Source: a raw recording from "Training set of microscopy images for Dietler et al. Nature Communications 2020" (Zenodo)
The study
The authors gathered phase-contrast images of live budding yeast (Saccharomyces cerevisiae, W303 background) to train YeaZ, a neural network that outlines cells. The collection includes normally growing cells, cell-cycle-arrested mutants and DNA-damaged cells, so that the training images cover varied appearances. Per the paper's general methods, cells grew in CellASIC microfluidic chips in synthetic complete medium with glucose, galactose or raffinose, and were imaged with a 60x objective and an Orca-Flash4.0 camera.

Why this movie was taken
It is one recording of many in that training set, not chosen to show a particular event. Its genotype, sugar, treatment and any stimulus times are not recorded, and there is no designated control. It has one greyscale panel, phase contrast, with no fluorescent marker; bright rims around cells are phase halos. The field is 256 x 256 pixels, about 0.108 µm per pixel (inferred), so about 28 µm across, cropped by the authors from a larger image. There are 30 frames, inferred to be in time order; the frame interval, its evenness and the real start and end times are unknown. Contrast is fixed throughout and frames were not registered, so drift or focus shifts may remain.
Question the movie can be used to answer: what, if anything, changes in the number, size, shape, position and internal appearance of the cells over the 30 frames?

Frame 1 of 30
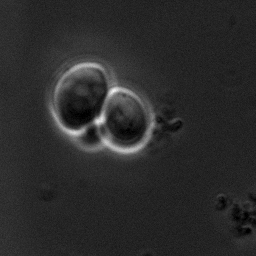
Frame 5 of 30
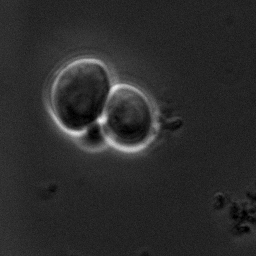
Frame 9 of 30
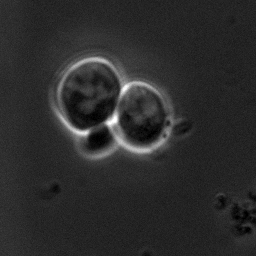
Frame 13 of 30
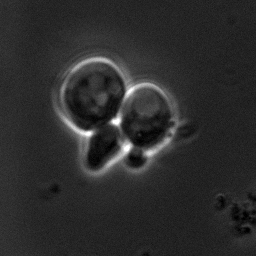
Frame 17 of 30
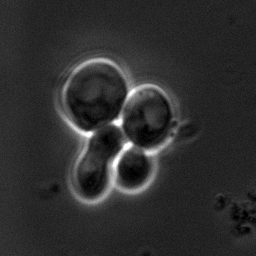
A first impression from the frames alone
The two-lobed body may be one cell with a broad, neckless projection, a third option the notes did not consider. Frames: the small body in the notch changes little until about frame 7, tapers at frames 10-12, then extends and swells into a lower lobe. The waist stays about 3 µm broad with no persistent septum. From about frame 17, and more clearly at frames 22-30, a thin line crosses its broad contact with the left mother. Established: yeast bud necks are held narrow by a septin collar, about 1 µm across. Inference: neither the waist nor the contact with the mother looks like an ordinary neck. Besides one elongated bud or a budded daughter, the body could be an already separated small daughter that made a wide, shmoo-like or hyperpolarised projection. The waist would then record the change from slow early growth to fast tip growth. Halo and overlap in depth could hide a narrow neck.

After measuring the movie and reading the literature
Two-lobed yeast outgrowth is probably one bud
A peanut-shaped yeast outgrowth that looked as if it might be a separate cell making a wide projection is more likely a bud of its big neighbour, because that neighbour stops growing just while the outgrowth enlarges.

The test that would decide this, a septin or membrane marker in depth, cannot be run on phase-contrast images. What follows is indirect and concerns one body in one movie.

What is seen: a small body sits in the notch from the start, tapers around frames 9-12 and extends from 2.8 µm (frame 8) to 9.8 µm (frame 20), leaving a 2.4-3.0 µm waist with no line across it. One part of the first reading needs correcting: the contact with the mother is about 2.2 µm, not much broader than the right cell's ordinary-looking neck at about 1.6 µm.

Is the body a separate cell? Growth offers an indirect test, since in budding yeast most growth is localized to the bud (PMC6303054). The left mother grows at 2.9 %/frame early, stops while the body extends, and then resumes. The plateau holds with a second edge estimator: 0.10 and -0.02 %/frame over frames 12-20. Eight of nine comparison mothers judged by eye to carry buds were likewise flat or shrinking; the ninth grew. Four of five unbudded cells grew; the fifth, crowded, was flat. A plateau is therefore suggestive, not proof. No other bud of the left mother is seen. A double line forms at the contact from about frame 18, as at the right neck around 24; reading this as septation is inference.

The volume budget points the same way, but less firmly. Alone, the body would gain about 16 %/frame over frames 12-20 (9.8 from frame 16), against 3.3 for it plus the left mother and 4.1 for the right pair. If 16-26 fL lay hidden under the mothers at frame 12, this argument would fail.

Extension coincides with near-synchronous budding in all three crops, which argues against a mating-type projection. Release from a G1 delay would fit but is not recorded. Crop_3 shows what a separate budded daughter looks like: its round neighbour keeps growing, unlike the left mother here.

The best reading is a single misshapen bud of the left mother, about 60%. Against it, the body already exists in frame 1 while the mother is still growing, and a grey spot between it and the right cell leaves its parentage uncertain. A budded daughter, or an old daughter overlapped by a new bud, remains possible.

Could the imaging have produced it? Single-plane phase contrast can hide overlap, and halos shift edges by tenths of a micrometre. There was no projection, averaging or registration; contrast is fixed. The cropped field and 30 stored frames could omit earlier history, so the body's origin cannot be recovered.

The source describes elongated cln-mutant populations but, in passages read, not this cell. Broad-necked buds are known. Interest is low to modest.

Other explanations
1. Small separated daughter making its own broad-necked bud, about 17%. For: present in frame 1; extends with the field's budding wave; crop_3's elongated cell buds at frames 10-12 while its round neighbour P keeps growing (1.8 and 1.4 %/frame); hidden starting volume could explain the fast growth. Against: here the left mother is flat, with no other bud seen; the waist is wider than the ordinary neck.
2. Overlap in depth: old small daughter in the notch plus a new left-mother bud beside it, about 14%. For: explains both frame 1 and the mother's plateau; axial budding puts new buds near the last site (established). Against: smooth outlines, no internal edge at the waist. Untested without z-sections.
3. Separated daughter with a neckless shmoo-like or hyperpolarised projection (the reader's reading), about 6%. For: broad waist, no visible septum. Against: the left mother's plateau, timing with ordinary budding, no shmoo-like cells noticed in 2 of 2 sister crops.
4. Halo or focus artefact producing the waist, about 3%. Against: both outlines show it over frames 14-30.
Why the bud would be misshapen (cyclin level, septin defect, pressure from neighbours, stalled growth) is untested; genotype unknown.

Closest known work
Nearest: PMC6303054 (opened): yeast blocked before budding grow isotropically and bud on release; most growth is localized to the bud, with only a minor mother contribution in G1. Same: growth shifts from mother to bud. Differs: optogenetic or cdk1-ts block, no two-lobed bud in the passages read. What is left as new is only the shape of one bud.
PMC2291192 (opened): cdc12-6 cln1 cln2 or shs1 cln1 cells form poor buds without a well-defined neck; loss of Bni1 widens necks. Same: misshapen, broad-necked growth. Differs: defined mutants; here the right cell's neck looks ordinary.
PMC7665014 (opened): source; elongated buds with continuous CLN2, no waist or time course of this cell.
PMC13721752 (opened): G1-cyclin arrest and synchronous release; cites CLN2 overexpression giving elongated, asymmetric cells.
PMC6763471 (opened): growth model with different wall extensibility in mother and bud.
PMC9217925 (opened): bud-phase mass growth; no shape result.
PMC4671653, PMC2845612 (abstracts only): septin-linked pseudohyphal forms.

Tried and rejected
Neck-bridge brightness as a test of open cytoplasm: halo-dominated, not decisive. Volume of crop_3's elongated cell: contours fell on an internal edge and volumes jumped (83-115 fL in neighbouring frames), so only its length and approximate neck are used. A check crop_2 'botbud' contour jumped between cells; re-seeded and re-measured in a check. Crop_3 U2 measured (-0.15, 0.30 %/frame) but left out of the count because the parent of its neighbouring bud is ambiguous. Crop_2 midL kept but noisy (jumps up to 16%). Right-mother frame 1 area wrong in a check, redone in a check. Budding synchrony and bud ownership judged by eye.

